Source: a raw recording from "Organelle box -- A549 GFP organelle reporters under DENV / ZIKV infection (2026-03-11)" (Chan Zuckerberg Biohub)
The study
Live A549 human lung adenocarcinoma cells, each well carrying one GFP-tagged organelle marker, were imaged in 3D every 6 h on a spinning-disk confocal, either uninfected (two wells) or with dengue or Zika virus. The collection allows each marker to be compared across conditions.

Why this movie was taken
It is one of the Zika-condition fields (well D4) for RPL36, a ribosome marker; nobody chose it for what it shows. Left panel, grey: GFP-RPL36, maximum projection that may not span the cells' whole depth, reduced in size, gamma 0.7, brightest parts may saturate. Right panel, grey: label-free phase of the same field, one plane. 0.353 µm per pixel. Four frames, at 0, 6, 12 and 18 h after the first; filming began a few hours after virus was added, exact delay and dose not given. No channel reports which cells are infected; predicted nucleus and membrane channels are not shown. Cells can move, divide or detach unseen between frames. No correction for bleaching, drift or focus was added. Fields of one well may overlap and are not independent replicates.

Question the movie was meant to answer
In a well given Zika virus, do the RPL36 signal's distribution or brightness, or the cells' shape, number or coverage, change over 18 h, and does any change differ from uninfected or dengue fields?

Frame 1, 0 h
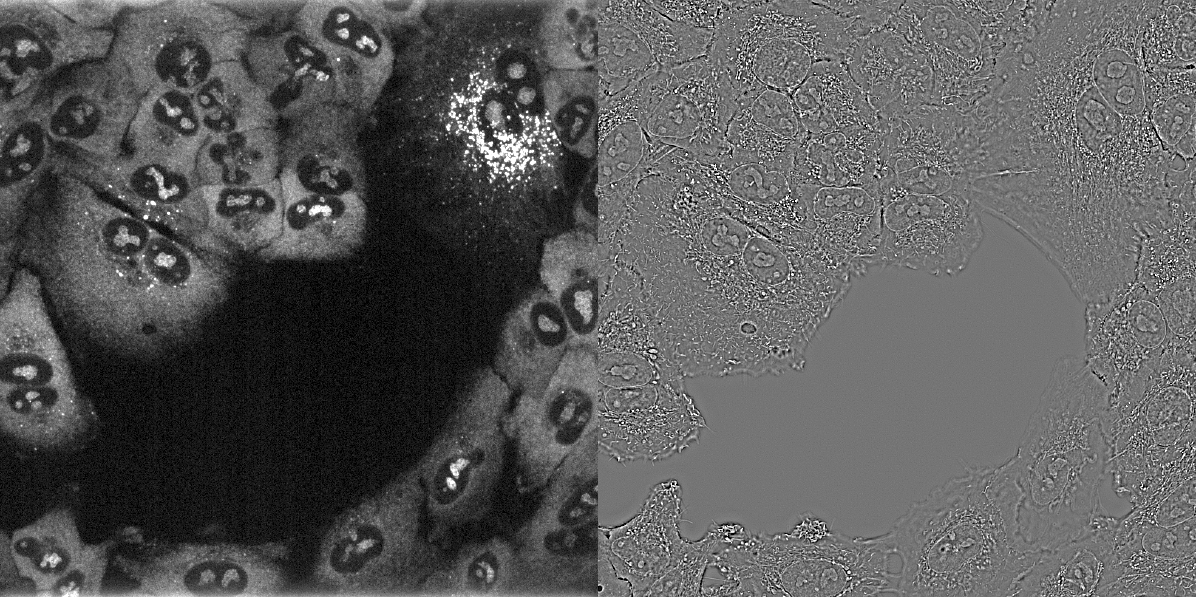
RPL36 is a protein of the large ribosomal subunit, so GFP-RPL36 follows ribosomes from assembly to use. It is made in the cytoplasm, imported into the nucleus, built into pre-60S particles in the nucleolus, then exported for translation. Here these A549 cells show that steady state: bright, often multilobed nucleoli, dark nucleoplasm and an even cytoplasmic haze of ribosomes. Nothing suggests nucleolar dispersal or a general loss of cytoplasmic ribosomes.

Zika carries a plus-strand RNA genome that host ribosomes translate at the ER, and in other work its replication compartments gather beside the nucleus (PMC6971992). The experiment asks whether ribosome distribution or the cell sheet shifts as infection proceeds. Several cells have a ribosome-poor patch beside the nucleus, but a Golgi or centrosomal region could exclude ribosomes too, and infection is not reported.

The epithelial cells surround a cell-free gap, and phase shows thin lamellae at its border, so the edge cells are spread and could migrate in. One huge cell with two nuclei has faint cytoplasm, from thinness or low expression, and dense bright puncta around its nuclei, already more numerous on the side facing the gap. These are probably lysosomes holding tagged protein or autofluorescent material, perhaps in a senescent-like cell; its state may predate the virus.

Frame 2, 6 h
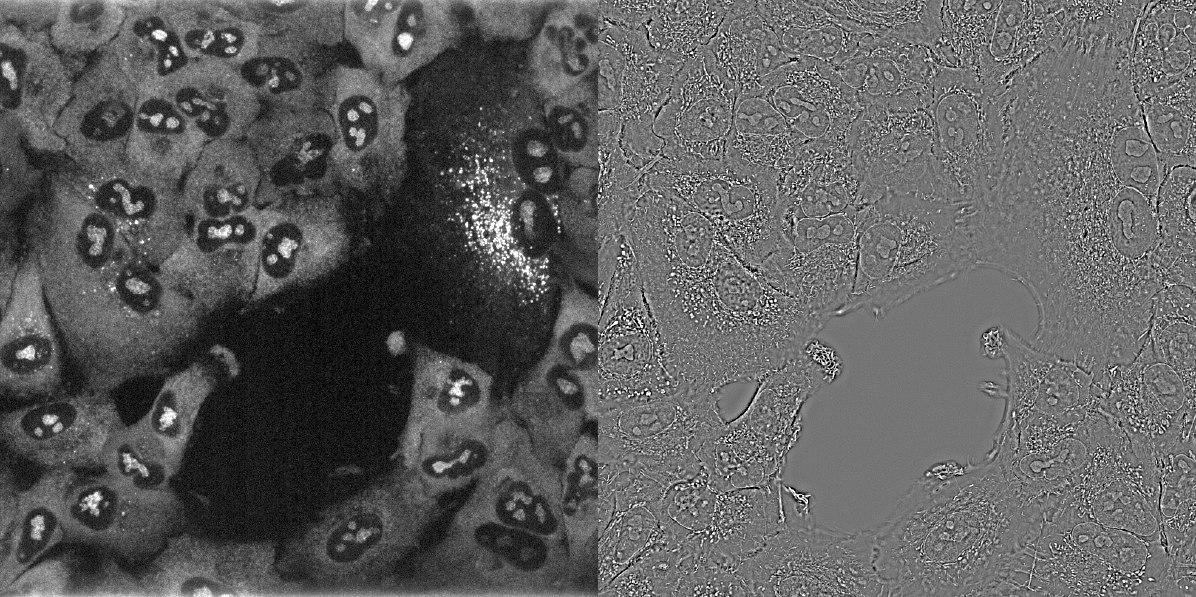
The epithelial sheet is closing its gap, both by spreading and by moving whole cells, as the lamellae at 0 h suggested it could. The open area has shrunk by about half as cells at the lower left and right extended into it and the giant cell's thin, smooth-edged lamella advanced. The giant cell's two nuclei have moved about 30 µm the same way, much further than the nearest cell at the top right, so its body is already travelling with its lamella. Such advance normally relies on actin-driven protrusion and new adhesion, though division may have added cells unseen.

Compact granular bodies sit on the gap margin, as they did along its lower edge at 0 h, and at least two carry RPL36 signal, so they contain cytoplasm. Similar caps sit on edge cells in uninfected wells, so blebs or retracting protrusions are likelier than a viral effect, though fragments of dying cells remain possible.

In the giant cell, the puncta now lie further toward the gap than the nuclei, about 20 µm from them rather than 12 µm, while the nuclei lie near the opposite border. This strengthens a bias present at 0 h and fits organelles arranged along a migrating cell's axis; lysosomes remain a plausible identity.

Nucleoli stay bright and cytoplasmic ribosomes diffuse, so ribosome supply shows no obvious collapse. Nothing here is specific to Zika.

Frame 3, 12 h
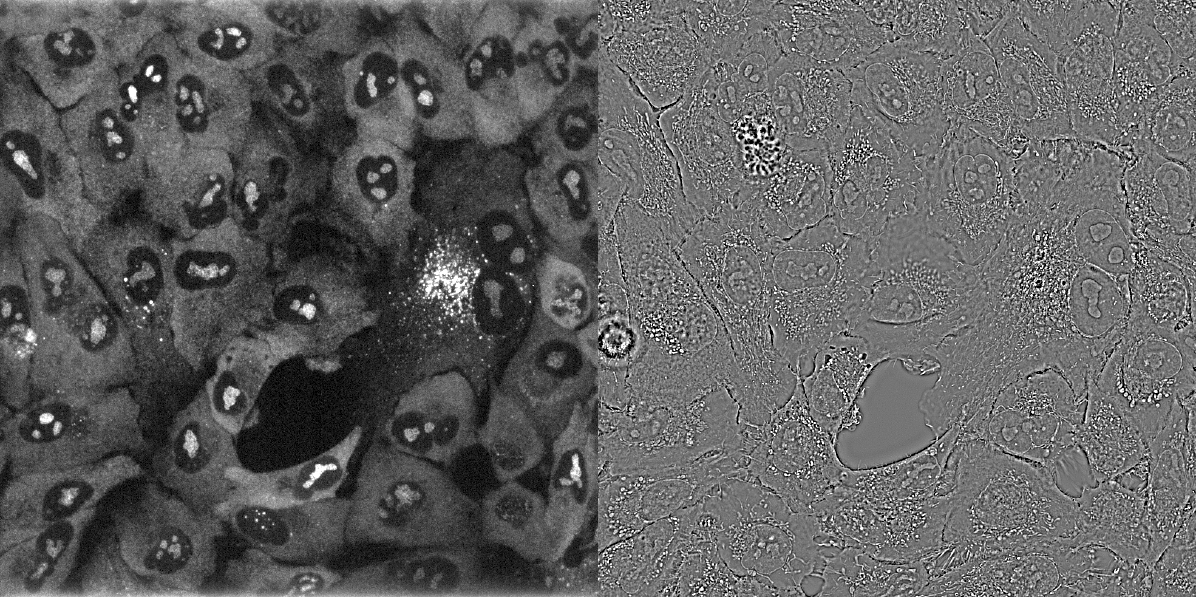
The sheet is converging on the gap and continues to close it by whole-cell movement as well as spreading. Only about one-seventh of the opening seen at 6 h remains, and nuclei above have shifted toward it with their cells. The giant cell's nuclei have advanced about another 30 µm, similar to the previous interval, with its lamella still spread ahead. Its puncta have gathered more tightly beside the nuclei, as lysosomes would if dynein drew them near the centrosome. The smooth, concave edge of a spindle-shaped cell suggests tension between its adhesions. A small opening to its right, crossed by fine streaks, suggests neighbours pulling apart and leaving retraction fibres.

Two adjacent smaller cells at the right have matching small nuclei with finely divided nucleoli, as expected of sisters reassembling nucleoli after mitosis, though no division was caught. Above them, a bright cell has RPL36 signal through much of its nucleus; recent division or nucleolar stress could explain it. A brightly labelled cell on the gap margin holds a few small vacuoles that exclude RPL36, which may be early stress.

A rounded granular body on the upper sheet lacks matching RPL36 signal, so it is debris or a dead cell, or lies outside the projected depth. Another at the left edge carries RPL36 and is probably a dying cell.

Most cells keep bright nucleoli and diffuse cytoplasmic ribosomes, with no clear Zika-linked loss.

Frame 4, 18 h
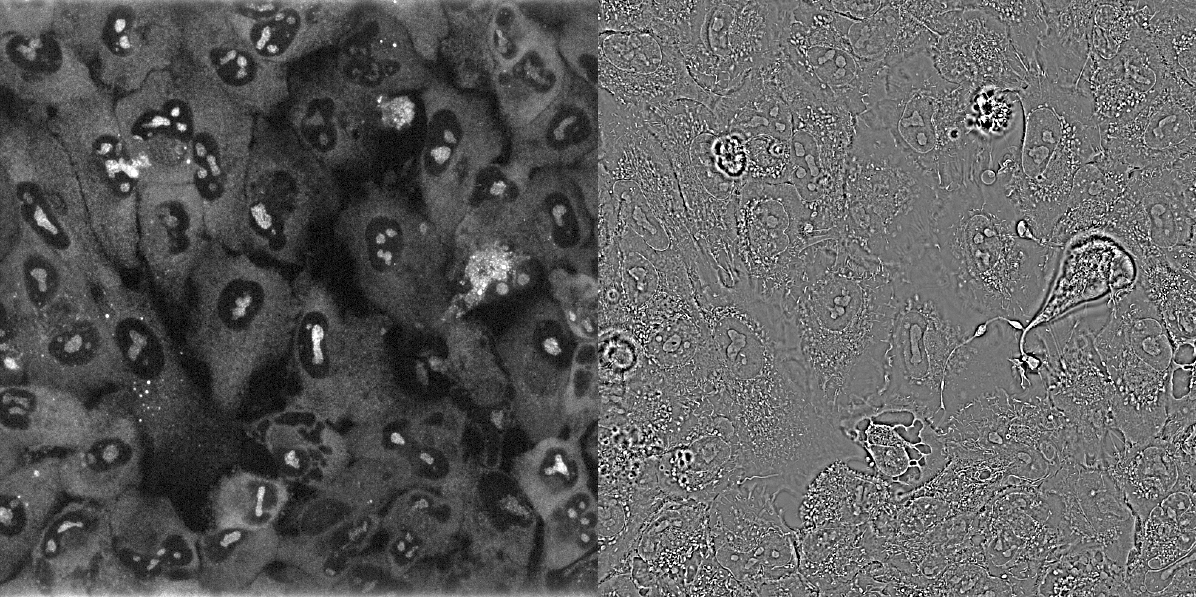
The giant cell has collapsed while its neighbours fill the old gap. Its broad lamella has shrunk to a thick, teardrop-shaped body trailing beaded fibres, as when adhesions fail and contracting actomyosin pulls the cell in, leaving retraction fibres. Its puncta are crowded into that body, partly because the cytoplasm has contracted, and two compact, round RPL36 bodies beside them are probably its nucleoli. It is probably detaching or dying, so the puncta's gathering at 12 h may have been an early step. Nearby cells have moved into the space it held, though ribosome-poor areas remain that may be thin lamellae or bare substrate.

At least two cells now hold large RPL36-excluding vacuoles. One beside the former gap has them packed around its nucleus; a cell there had small ones at 12 h and may be the same. The other, at the right edge, has two about 7–9 µm across. Zika drives ER-derived vacuolation in other cells (PMC6971992), but stress or degeneration could also explain this. Vacuolated cells also appear at this time in two other Zika fields, though not clearly in two uninfected ones.

Three rounded granular bodies carrying RPL36 are probably dying cells or remnants; one at the left edge was there at 12 h. Another lies near the body that lacked RPL36 then and may be the same.

Most cells keep bright nucleoli and diffuse ribosomes. Attributing these injuries to Zika still needs an infection marker.

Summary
GFP-RPL36 follows ribosomes from their assembly in nucleoli to the cytoplasm, where they translate the cells' mRNAs and, in infected cells, would also translate Zika's plus-strand RNA. Most of these A549 cells keep both pools throughout, with bright nucleoli, dark nucleoplasm and a diffuse cytoplasmic haze. The main change is in the sheet. At 0 h, the epithelial cells border a wide gap with thin lamellae. By 6 h, spreading and whole-cell movement have closed about half of it. By 12 h, only about one-seventh of the 6 h opening remains, and by 18 h cells or thin lamellae occupy most of the old gap. Nuclei in view rise from roughly 30 to over 40, through division or arrivals not caught here.

A giant, ribosome-poor cell with two nuclei advances about 30 µm in each of the first two intervals while its puncta gather beside its nuclei (by 12 h). At 18 h, a contracted teardrop with retraction fibres and crowded puncta is probably that cell detaching or dying. At least two other cells are strongly vacuolated, and rounded bodies mark probable deaths.

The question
The movie answers this partly, and comparison fields add to it. Coverage and apparent cell number rise and the gap closes (0–18 h), so migration, and probably growth, continue in this Zika-condition well. Coverage also rises in two uninfected fields, so closure is not a Zika effect. Most cells show no obvious change in RPL36 distribution. Typical cytoplasmic signal falls by very roughly 15%, but by more than 20% in the uninfected fields, so there is no sign of a Zika-specific ribosome loss; gamma, thinning cells and uncorrected bleaching limit this measure. Shape changes are limited to a few cells: collapse, vacuolation and rounding, mostly at 18 h.

Vacuolation is the candidate difference. Large vacuoles appear in several cells of two other Zika fields at 18 h, but not clearly in two uninfected fields; one dengue field had one cell with smaller ones. This suggests a link to virus without proving one: fields are few, Zika fields come from one well, uninfected fields were generally sparser, and infection is unmarked. The timing is plausible, since Zika-infected A549 layers elsewhere began to round and lose impedance about 24 h after infection at a multiplicity of 1 (PMC9431523).

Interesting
1. The vacuolated cells (18 h, one perhaps already starting at 12 h) exclude RPL36 from large compartments. They could be ER swollen by Zika, as reported in other cells before a paraptosis-like death (PMC6971992), or swollen endosomes in stressed cells. Vacuolation is clear, but its cause is uncertain. ER and endosome markers with viral envelope staining, and counts across more wells matched for density, would test this.

2. The giant cell's puncta gather (12 h) before the probable collapse (18 h). They may be lysosomes with undegraded ribosomal protein, or autofluorescence, in a senescent-like cell. It shows no large vacuoles beforehand, so its collapse may have a different cause. The gathering is clear, but the puncta's identity and link to collapse are guesses. LysoTracker, untagged cells, senescence staining and imaging every few minutes would help.

3. A few cells at the right have dim or finely divided nucleoli (12 h). Two neighbours with matching small nuclei look like recent sisters, and an uninfected field also holds cells without clear nucleoli, so mitosis is my favoured explanation for them, with moderate confidence. A third, with RPL36 signal through its nucleus, lies near where a vacuolated cell appears at 18 h, so stress is possible there; Zika disrupts nucleoli in neural progenitors and neurons (PMC5709411). Frequent imaging would reveal divisions, while nucleolin, p53 and viral staining could test for stress.

